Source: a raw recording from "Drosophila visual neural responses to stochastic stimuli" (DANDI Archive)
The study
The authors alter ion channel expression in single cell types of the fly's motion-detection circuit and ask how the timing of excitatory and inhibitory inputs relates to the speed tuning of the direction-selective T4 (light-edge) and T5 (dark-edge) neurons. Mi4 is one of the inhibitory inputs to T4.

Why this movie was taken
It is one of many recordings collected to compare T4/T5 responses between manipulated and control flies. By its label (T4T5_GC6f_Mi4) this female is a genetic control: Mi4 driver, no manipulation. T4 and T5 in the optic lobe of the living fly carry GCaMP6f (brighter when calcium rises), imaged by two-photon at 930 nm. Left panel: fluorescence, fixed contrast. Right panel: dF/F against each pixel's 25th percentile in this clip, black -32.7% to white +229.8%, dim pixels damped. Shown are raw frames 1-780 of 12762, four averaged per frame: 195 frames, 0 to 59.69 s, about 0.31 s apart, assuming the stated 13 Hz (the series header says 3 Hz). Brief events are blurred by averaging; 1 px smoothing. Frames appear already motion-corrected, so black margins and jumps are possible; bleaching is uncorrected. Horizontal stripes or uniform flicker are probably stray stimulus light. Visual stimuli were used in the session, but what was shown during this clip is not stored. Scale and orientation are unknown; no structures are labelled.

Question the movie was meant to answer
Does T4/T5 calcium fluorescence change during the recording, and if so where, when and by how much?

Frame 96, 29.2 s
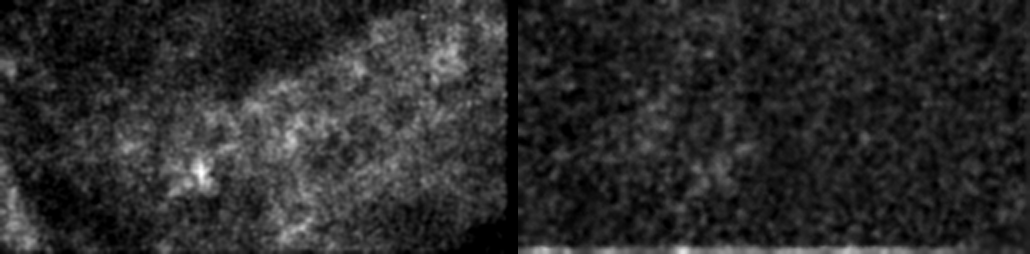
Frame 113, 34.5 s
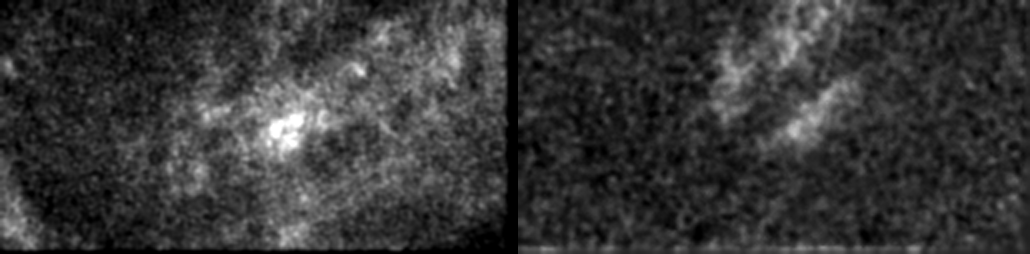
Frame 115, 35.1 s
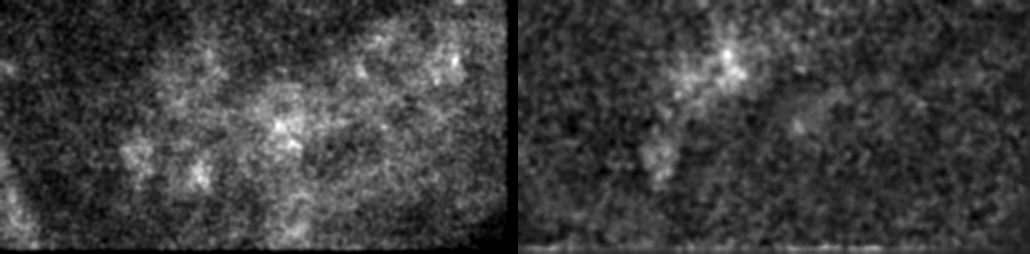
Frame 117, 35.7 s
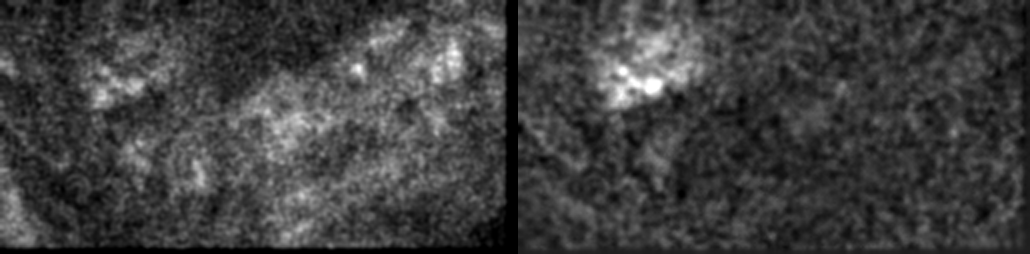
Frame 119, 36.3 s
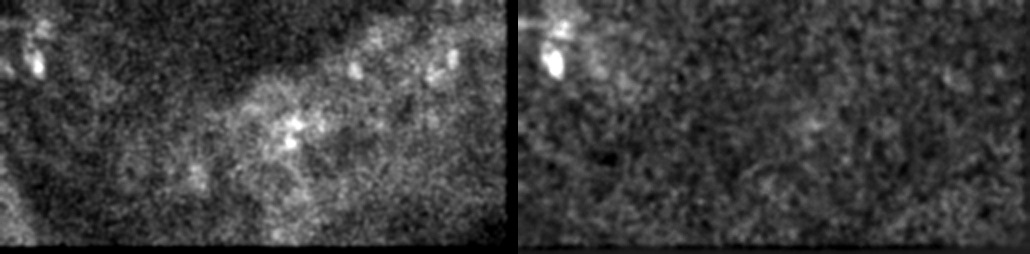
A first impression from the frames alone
A sustained signal follows both dimming episodes regardless of travel direction. Frames: the same lower-end spot stays raised for about five seconds after the inward dimming run (about 25-30 s) and again after the outward one (about 49-54 s). It has no comparable tail after the outward brightening run, where it is dull by about 38 s. Established: GCaMP6f decays in well under these times, and T5 is usually described as responding to moving dark edges. Inference: this site may carry a tonic darkness signal that depends little on direction, from maintained OFF input or slow clearance. That would be a luminance component in a population studied for motion.

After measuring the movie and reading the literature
Slow calcium tail after two dark sweeps
In one fly, one small branched site among motion-detecting neurons stayed bright for about seven to eight seconds around each of two inferred dark sweeps (2 of 2), then returned to baseline while the screen was still dark, so it is a slow passing response and not a steady darkness signal.

A T4 or T5 neuron should answer a moving edge briefly and mainly in one direction. The first reader saw a site at the lower end of the labelled band stay bright after both dimming episodes and suggested a tonic darkness signal.

What would settle this could not be tested: the stimulus is not stored, there is one dark sweep per inferred direction, no full-field dimming and no reference dye, and T4 and T5 cannot be told apart.

The observation holds: 2 of 2 dark sweeps, at one site in one fly. After stray light is removed, the spot is 79% above baseline just after the first darkening and 44% at 27.4-30 s. After the second it is 50%, then 29% at 52-54.5 s. Each run lasts about seven to eight seconds, partly during the sweep. Two branches and a thin fibre follow it.

Tonic darkness is not supported. The site is at baseline by about 31.4 and 55.7 s, before the screen brightens, and late in the first dark period. Nor is the site purely dark-driven. It rises after one of two light sweeps (37%, or 25% with the strictest correction), fires at 40.3 s in steady light, and is raised at the start of the clip for unknown reasons.

Other events at the spot decay in about one second, so decay after one burst is unlikely, though slow clearance of a large load is not excluded. The step-like fall also fits several arbors taking turns.

Could the processing have made it? Averaging four frames could merge short bursts into a plateau but cannot create seven seconds of signal. Clipping hides part of the first peak. The change panel was not used. Registration shifts are at most one pixel, but the tails are slightly less sharp than later frames, and single control blocks reach +27%, matching the weakest tail. One plane cannot exclude a small focus change. The one-minute excerpt of a longer recording limits the count to two.

Repetition is weak. Post-dark tails recurred above chance in 1 of 5 other movies, and the same block test in the main movie gave p=0.06. Post-light tails in three other movies do not survive correction for 12 tests.

The nearest paper opened, PMC8371135, shows sustained OFF calcium in Tm9, a T5 input. That suggests a cause but does not show it here. What remains new is one long-lasting site. The source paper could not be read.

A slow response around dark sweeps in one or a few arbors is most likely (about 0.5); overlapping or spontaneously active arbors come next (0.32).

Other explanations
1. Several overlapping arbors active in turn, or an active site with spontaneous bursts. About 0.32. For: step-like fall with a bump near 29 s; events at 0.3-3.4 and 40.3 s; response to a light sweep; a line labelling T4 and T5. Against: both long episodes begin with a dark sweep and share branches and fibre.

2. Tonic darkness (luminance) component. About 0.06. For: follows both dark sweeps. Against: at baseline in all three late-dark windows.

3. A dark edge still moving on a part of the screen that adds little stray light. About 0.06. For: the stimulus is not stored. Against: stray light and population responses mostly settle by about 27 and 51 s, though one site in rec_15983178 peaks at about 28 s.

4. Focus, movement, stray light or scaling. About 0.05. For: sharpness is slightly lower in the tails, and single control blocks reach +27%. Against: branch-shaped footprint, shifts of at most 1 px, mean control change near zero, same result with three corrections.

5. Slow calcium clearance after a large load. About 0.01. For: the right branch decays with tau 2-3 s. Against: plateau, and tau near 1 s for smaller events at the spot. Not excluded for large loads.

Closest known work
Nearest opened: PMC8371135 (passages read). Same: Tm9, a main T5 input, shows sustained calcium to full-field OFF flashes while Tm4 is transient. Differs: it is the input cell, and flashes lasted 2 s in the flash experiment. Left as new: only a 7-8 s elevation at one T4/T5 site around two dark sweeps, in one fly.

- PMC6917495 (passages read). Same: plateau-like T5 depolarisation on the leading side for long flashes. Differs: 160 ms flashes, and depolarisation decays quickly at offset.
- PMC5582866 (passages read). T4/T5 direction selectivity about 0.8 for ON and OFF edges; no tails in the passages. The spot here follows both inferred directions.
- PMC8769539 (passages read). GCaMP6f T4/T5 terminals with moving edges; no multi-second tails in the passages.
- PMC13211874 (passages read). C2 feedback sharpens ON timing; Mi1 has a sustained plateau to light.
- PMC10522332 (passages read). Similar preparation; ROIs sorted by light against dark edges.
- Agrochao et al. 2020, recalled from memory as reporting T4/T5 responses to stationary edges, was not found or opened; a lead only.

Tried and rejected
- Single-exponential fits of the spot tail: unconstrained.
- Block z test without detrending: 19 blocks in rec_15983178, cut to 6 after subtracting the per-frame spatial median. That step also removes tissue-wide tails, so it may miss some.
- Phase correlation failed; plain cross-correlation used instead.
- Stray-light masks in some other movies contained neural pixels, so stimulus timing there is less certain, least clear in rec_15982720.
- T4 against T5, and direction with repeats: not testable here.

